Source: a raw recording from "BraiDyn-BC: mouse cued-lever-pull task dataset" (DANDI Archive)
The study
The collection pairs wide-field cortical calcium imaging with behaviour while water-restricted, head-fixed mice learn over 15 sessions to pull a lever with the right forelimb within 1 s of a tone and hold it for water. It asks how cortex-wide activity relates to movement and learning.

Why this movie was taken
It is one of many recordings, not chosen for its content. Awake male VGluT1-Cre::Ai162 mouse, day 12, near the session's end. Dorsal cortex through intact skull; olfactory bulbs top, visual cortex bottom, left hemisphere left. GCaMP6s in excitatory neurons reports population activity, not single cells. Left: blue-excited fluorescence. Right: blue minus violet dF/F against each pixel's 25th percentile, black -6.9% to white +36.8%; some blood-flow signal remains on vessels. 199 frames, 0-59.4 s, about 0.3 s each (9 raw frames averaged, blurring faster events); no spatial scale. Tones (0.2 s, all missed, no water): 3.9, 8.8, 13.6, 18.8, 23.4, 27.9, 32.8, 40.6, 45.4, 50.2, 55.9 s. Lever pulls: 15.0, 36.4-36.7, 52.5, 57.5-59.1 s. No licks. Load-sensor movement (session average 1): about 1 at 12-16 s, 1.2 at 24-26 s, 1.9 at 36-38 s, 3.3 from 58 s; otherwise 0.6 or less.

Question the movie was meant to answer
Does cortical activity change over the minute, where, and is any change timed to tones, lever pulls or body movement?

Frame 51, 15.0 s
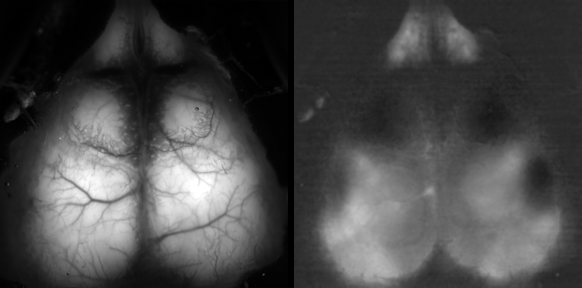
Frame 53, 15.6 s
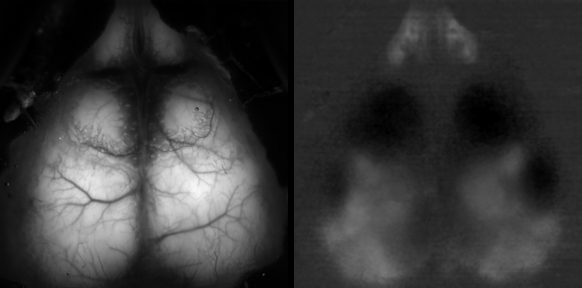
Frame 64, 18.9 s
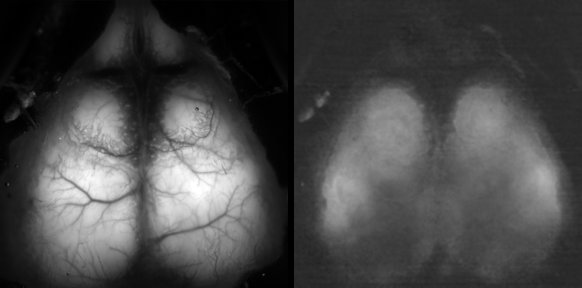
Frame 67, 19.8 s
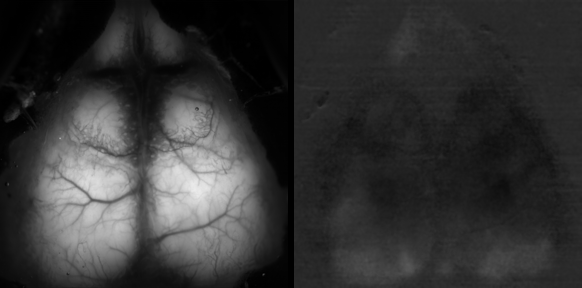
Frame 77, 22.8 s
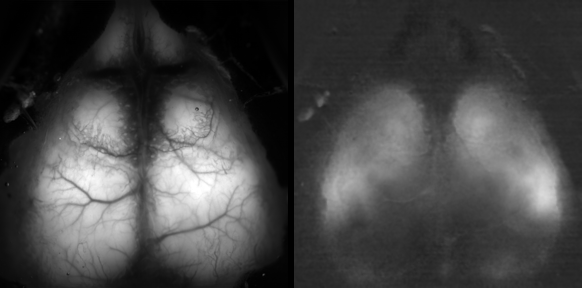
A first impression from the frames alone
During movement, frontal-lateral cortex falls below its usual level as posterior cortex rises. Frames: at 15.0-15.6, 37.2 and 57.9-59.4 s paired frontal ovals and lateral patches darken with sharp borders next to strongly active posterior cortex. By 38.7-39.0 s the dark zone forms a continuous frontal-lateral arc that is the near complement of the bright arc at 22.8 s. Established: movement and arousal usually raise activity widely across dorsal cortex, so a deep frontal motor fall during lever pulling is unexpected. Inference: withdrawn thalamic drive, inhibition, or an end to whisking and orofacial activity could cause it. Blood-flow overcorrection is a serious alternative.

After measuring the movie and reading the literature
Frontal cortex loses activity bursts during body movement
In all four bouts of body movement in one mouse, the outer front of the cortex was less active than its resting average while the back became strongly active, but only two or three bouts stood out from rest, how deep the fall goes depends on blood-flow correction, and none of five other mice showed it.

The decisive tests, face video, a calcium-insensitive control and unit recordings, could not be run, and replication came out against generality: 0 of 5 other mice showed the effect.

When this mouse, missing every tone late in its session, moved its body, its cortex divided in two. Visual and medial somatosensory cortex and the olfactory bulb became strongly active while paired frontal regions fell from their usual bursting level. Undoing the display gamma recovers the uncorrected blue signal, and frontal blue was below its resting median in 4 of 4 bouts. Only 2 of 4 were lower than every bout-free window of equal length in blue, 3 of 4 after correction. Shifted copies of the four windows never matched the pooled fall, but I chose the windows after viewing. The recorded load bins alone give 0.033 in blue and 0.067 corrected, and the first movement bin, 12-14 s, was high rather than low. Drift, motion and saturation do not explain the fall.

'Deep' is unsettled. At 39.0 s blue is about 1% under its 25th percentile and corrected 6%; at 59.4 s blue is above it. The rest is an inferred violet rise, consistent with falling blood volume. Subtracting it may be right: vessels suggest a weight near 1, although shared brightness or motion would look the same. Regression like the authors' removes those dips, although its slope is biased by neurovascular lag. Resting blue troughs are as deep or deeper, so frontal cortex loses bursts rather than going uniquely low. Lateral patches are unexceptional in blue in every bout. The low-load pull at 52.5 s comes with a frontal peak, so this is not a response to pulling itself.

In all five other mice frontal activity correlates positively with movement, weakest in the resting one, and restricting to lick-free bins reveals no clear fall. This weakens an orofacial explanation and the idea that lack of licking makes the difference. Engagement, arousal, inhibition and thalamic drive are untested.

The source paper describes pull-aligned motor activity and posterior traces following pupil, but I found no frontal fall. The nearest opened study has the same geography: voltage flat to slightly negative in lateral motor cortex and positive in medial somatosensory and posterior cortex with arousal, with frontal hemodynamics negative. What remains is a one-mouse calcium example.

The 25th-percentile baseline and one-minute excerpt could make troughs look darker and bouts look typical; nine-frame averaging would not create multi-second falls. So: a modest frontal quieting in one recording, of uncertain depth and cause.

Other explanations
A. Overcorrection creates the below-baseline depth, about 35%. For: blue near or above baseline when corrected is dark; regression removes it. Against: vessel-based weight near 1. As explanation of the whole frontal fall, about 10%: blue alone falls in 4 of 4 bouts.

B. Active inhibition or withdrawn thalamic drive, about 15%, untested. For: falls close to the posterior rise. Against: equal or deeper resting troughs; bulk calcium signal cannot separate inhibition from absent excitation.

C. End of whisking or mouth activity, about 25%, untested. For: no licks in this clip. Against: lick-free movement bins in the other mice show no frontal fall.

D. Chance or individual peculiarity, about 25%. For: four bouts, one mouse, two bouts unexceptional in blue, 0 of 5 repeats. Against: shift tests.

E. Drift, motion, clipping, under 5%: detrending retains it; no frontal saturation. About 8% of right medial somatosensory pixels clip in blue.

F. Averaging, projection or excerpting. Nine-frame averaging blurs but would not create multi-second falls. The 25th-percentile baseline makes any trough look dark and a 60 s excerpt fixes that baseline. Single-photon blurring and the subtraction affect depth. Excerpt choice could make four bouts look typical of the session.

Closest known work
Nearest: PMC11209646 (opened). Wide-field voltage rises with pupil in medial somatosensory, auditory and most posterior areas, is zero to slightly negative in lateral motor cortex, and hemodynamics correlates negatively in frontal motor areas. Same: regional split and frontal blood-volume direction. Differs: voltage sensor, pupil/orofacial measures, averaged trials. Left as new: only the calcium example with load-sensor bouts in one disengaged mouse.

PMC5883328 (opened): running hyperpolarizes barrel cortex and LM while limb sensorimotor and auditory areas depolarize. Frontal cortex not isolated.

PMC8285666 (opened): whisker-evoked suppression of tongue/jaw motor and sensory cortex, confirmed by firing, in trained lick withholding. Differs: brief, stimulus-evoked.

PMC10120783 (opened): locomotion raises calcium broadly; passages read showed no frontal fall during walking.

PMC6893036 (not opened; abstract): frontal oxygenation rises in locomotion.

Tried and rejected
My earlier view that most of the corrected depth is overcorrection: withdrawn to unresolved, because the vessel-based weight is near 1. Licking as the difference between mice: came out against. Lever pull as trigger: rejected. Motion, frontal saturation, slow drift: rejected. Whole effect from violet subtraction: rejected for the mean fall. Generality: not supported. Lateral patches in blue: not established. Burst loss in the resting mouse: unexceptional. Tone timing: not tested. Searches for grooming, locomotion remapping, hemodynamics and anterolateral decreases gave no closer match.

